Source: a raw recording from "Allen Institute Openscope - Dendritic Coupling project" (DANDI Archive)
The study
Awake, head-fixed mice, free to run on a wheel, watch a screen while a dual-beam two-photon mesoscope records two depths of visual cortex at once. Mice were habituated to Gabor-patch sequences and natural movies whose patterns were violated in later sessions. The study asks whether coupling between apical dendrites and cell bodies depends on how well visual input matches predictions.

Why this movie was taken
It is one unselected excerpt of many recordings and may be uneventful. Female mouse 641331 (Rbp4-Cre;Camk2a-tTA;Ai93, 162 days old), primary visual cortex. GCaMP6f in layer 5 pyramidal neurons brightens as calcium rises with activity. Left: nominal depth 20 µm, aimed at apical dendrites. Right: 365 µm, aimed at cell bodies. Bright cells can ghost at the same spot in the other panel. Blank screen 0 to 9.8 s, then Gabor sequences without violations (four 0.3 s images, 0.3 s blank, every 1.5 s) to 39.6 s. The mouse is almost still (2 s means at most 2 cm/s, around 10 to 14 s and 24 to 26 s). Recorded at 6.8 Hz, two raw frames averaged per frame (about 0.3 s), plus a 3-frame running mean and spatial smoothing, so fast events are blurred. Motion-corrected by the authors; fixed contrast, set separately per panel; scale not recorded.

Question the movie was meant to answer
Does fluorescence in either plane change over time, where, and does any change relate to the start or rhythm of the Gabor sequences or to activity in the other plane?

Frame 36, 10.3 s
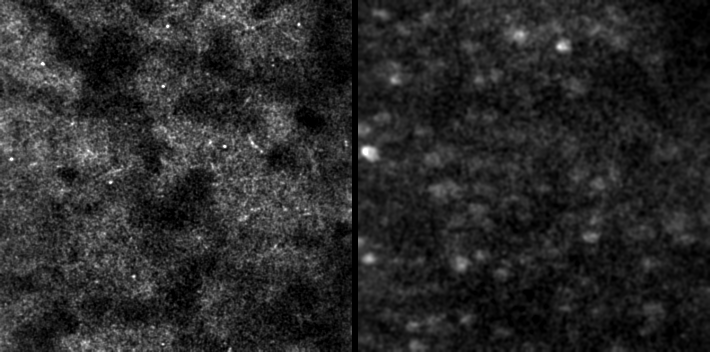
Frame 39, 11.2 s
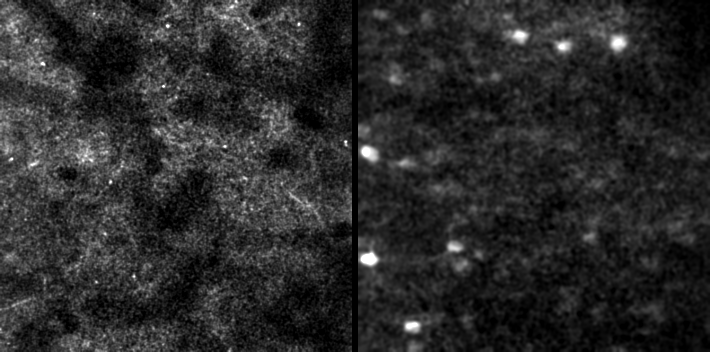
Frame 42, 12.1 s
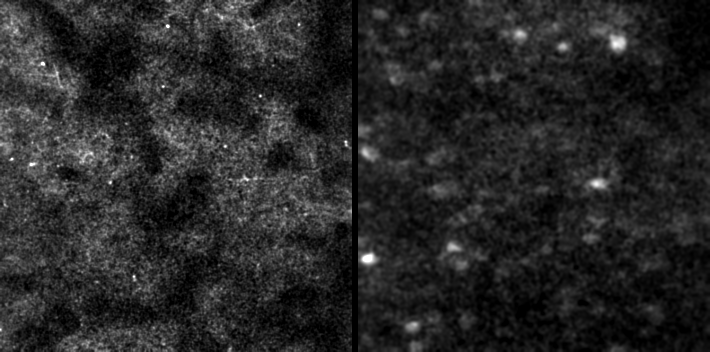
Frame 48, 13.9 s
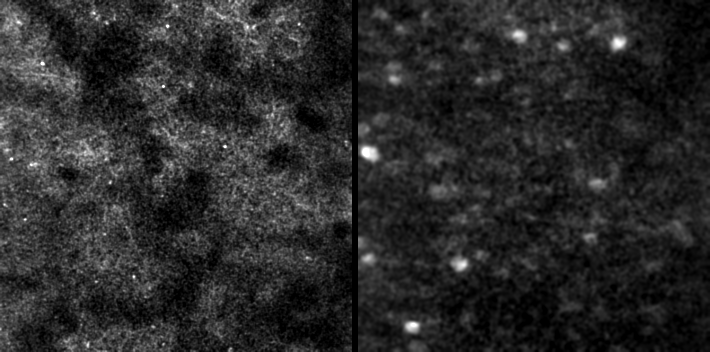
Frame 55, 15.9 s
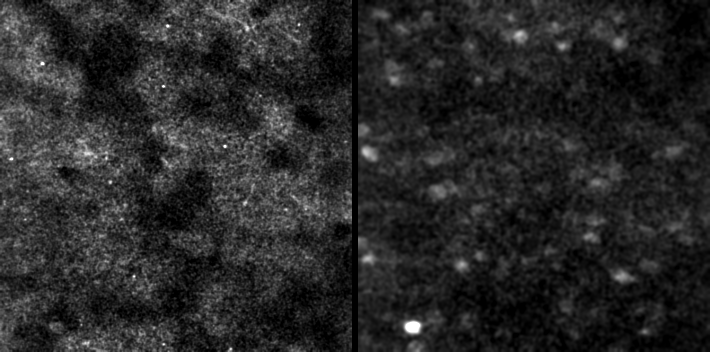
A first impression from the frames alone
The recurring tuft set may start at one phase of the Gabor sequence, skipping most cycles. Seen: the same segments rise at about 10.0-10.3, between 24.8 and 25.4, from 29.8 and from 34.2 s. Using the stated 9.8 s start and 1.5 s period, these onsets all fall roughly 0.2-0.6 s after a sequence began. The notes looked for a response in every cycle and found none, and they called the 30.4 s event late because they judged its peak rather than its onset. Inference: the tuft may respond unreliably to one early image, so bouts are rare but phase-locked. Only four events exist, two accompany slight movement, and the phase pattern was found after the fact at 0.3 s sampling.

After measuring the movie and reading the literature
Recurring dendrite set loosely follows the picture sequence
In one 40-second recording from one mouse, overlapping sets of dendrite pieces in visual cortex brightened together four times in about 20 repeats of a picture sequence, with smaller rises at a similar phase in 5 to 8 other repeats, but four events cannot prove that the pictures set the timing.

What cannot be settled comes first. Phase-locking needs many events, long blanks and the identity of each sequence; this excerpt has four large events, 9.8 s of blank and no identities.

What is seen: overlapping sets of scattered layer 5 tuft segments brighten together at about 10.6, 25.6, 30.4 and 34.5 s. A stimulus-blind comparison of frames finds these moments, and a template from any three finds the fourth, beyond 200 random quadruples. The margin shrinks once the field mean is regressed out and is modest after detrending. The set is not fixed: the right-centre segment joins 3 of 4 bouts, a left segment 1 of 4, and the 10.6 and 30.4 s bouts share little. Lateral motion and focus change are poor explanations, though ghosts of deep cells add some spots.

Processing matters. Averaging two raw frames plus a three-frame mean can advance an apparent onset by up to 0.3 s and blurs neighbouring 0.3 s images, so no single image can be named. It would not by itself create a recurring spatial pattern, but choosing a 40 s excerpt and a phase after the fact could create apparent locking.

Half-rises fall 0.23-0.48 s after sequence onset, yet p ranges from 0.002 to 0.31 with definition and is usually non-significant without the first bout, the start of stimulation. More informatively, peaks of the same set occur in 9 to 12 of 19 full cycles, all at 0.46-1.11 s, and the 1.5 s component persists outside the bouts. So the set responds unevenly and still misses 7 to 10 cycles. Against a set-specific reading, templates from the blank carry almost as much rhythm, the wider V1 field carries it, each cycle's maximum is only loosely clustered, and somatic transients peak mostly in a different phase bin.

I favour an uneven visual response (45%). Chance-timed spontaneous or arousal bouts remain close (30%): two of four bouts accompany slight movement, PM brightens at three of four, and recurring patterns also occur in natural movies. Orientation gating is untested (20%): in the sister dataset sequences take one of four orientations.

None of four other movies reproduced the set, but only PM was a usable test. No paper for this dataset was found. The nearest opened, PMC10192216, already describes per-sequence Gabor responses of distal dendrites, and PMC6974354 describes branches of one tuft firing together. What is left as new is small: possible intermittent, phase-consistent recurrence, in one mouse and one excerpt.

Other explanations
(1) Spontaneous, movement- or arousal-linked bouts at similar phases by chance, about 30%. For: 2 of 4 bouts lie in the slight-movement windows, although that overlap has chance p 0.18; p depends on definition; PM left mean also rises at 3 of 4 bouts (10.6, 30.4, 34.5 s); similar recurrence in natural movies. Against: 2 of 4 bouts without movement; held-out peaks at the same phase. (2) Feature-gated response, about 20%. In the sister dataset each sequence's mean orientation is drawn from four (PMC10192216); if so here, a tuned set would answer about a quarter of cycles; 4 of about 20 fits. Against: untested, and the block here is called 'rotate', so the design may differ. (3) Artefact, about 5%: lateral shifts <=0.15 px, no recurrence of dimming pixels, recurrence survives masking. But ghosts exist: two neighbouring somatic peaks near (255-266, 41-46) correlate 0.53-0.54 with the set, at the coordinates of bright left-panel spots.

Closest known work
Nearest: PMC10192216 (opened, passages), same programme and 1.5 s A-B-C-D-grey sequence, L5 distal dendrite ROIs with clear Gabor responses and per-sequence traces; differs in imaging planes separately and showing ROIs selected as consistently responsive. PMC10860604 (opened, passages): sequence-averaged dendritic responses and violations; states orientation tuning could not be measured. PMC6974354 (opened, passages): in awake V1, branches of one L5 tuft co-activate (r about 0.92) in darkness and with gratings, and vision and running both raise tuft signal; no rapid-sequence phase test. PMC11677229, PMC10849505, PMC7001879 seen only as search hits. Left as new: only the possible intermittent, phase-consistent recurrence of one overlapping set within 30 s, in one movie.

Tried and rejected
Four-event Rayleigh test alone: definition-dependent. Field-mean regression: fitting with the bouts may leak noise against recurrence, fitting without them inflates it (matched null mean 5.66). A check returned nothing. Windowed high-pass in other movies gave window-length artefacts. Fixed ROIs from single bright components did not show one set in all four bouts, nor did simple event-map correlation exceed 0.06. Somatic transients: 54 peaks in the stimulus period, phase R 0.24, most (18) in the first 0.3 s bin, so deep cells do not share the tuft phase. Field mean with bouts cut out ranks 5th or 6th, not first, at 1.5 s.

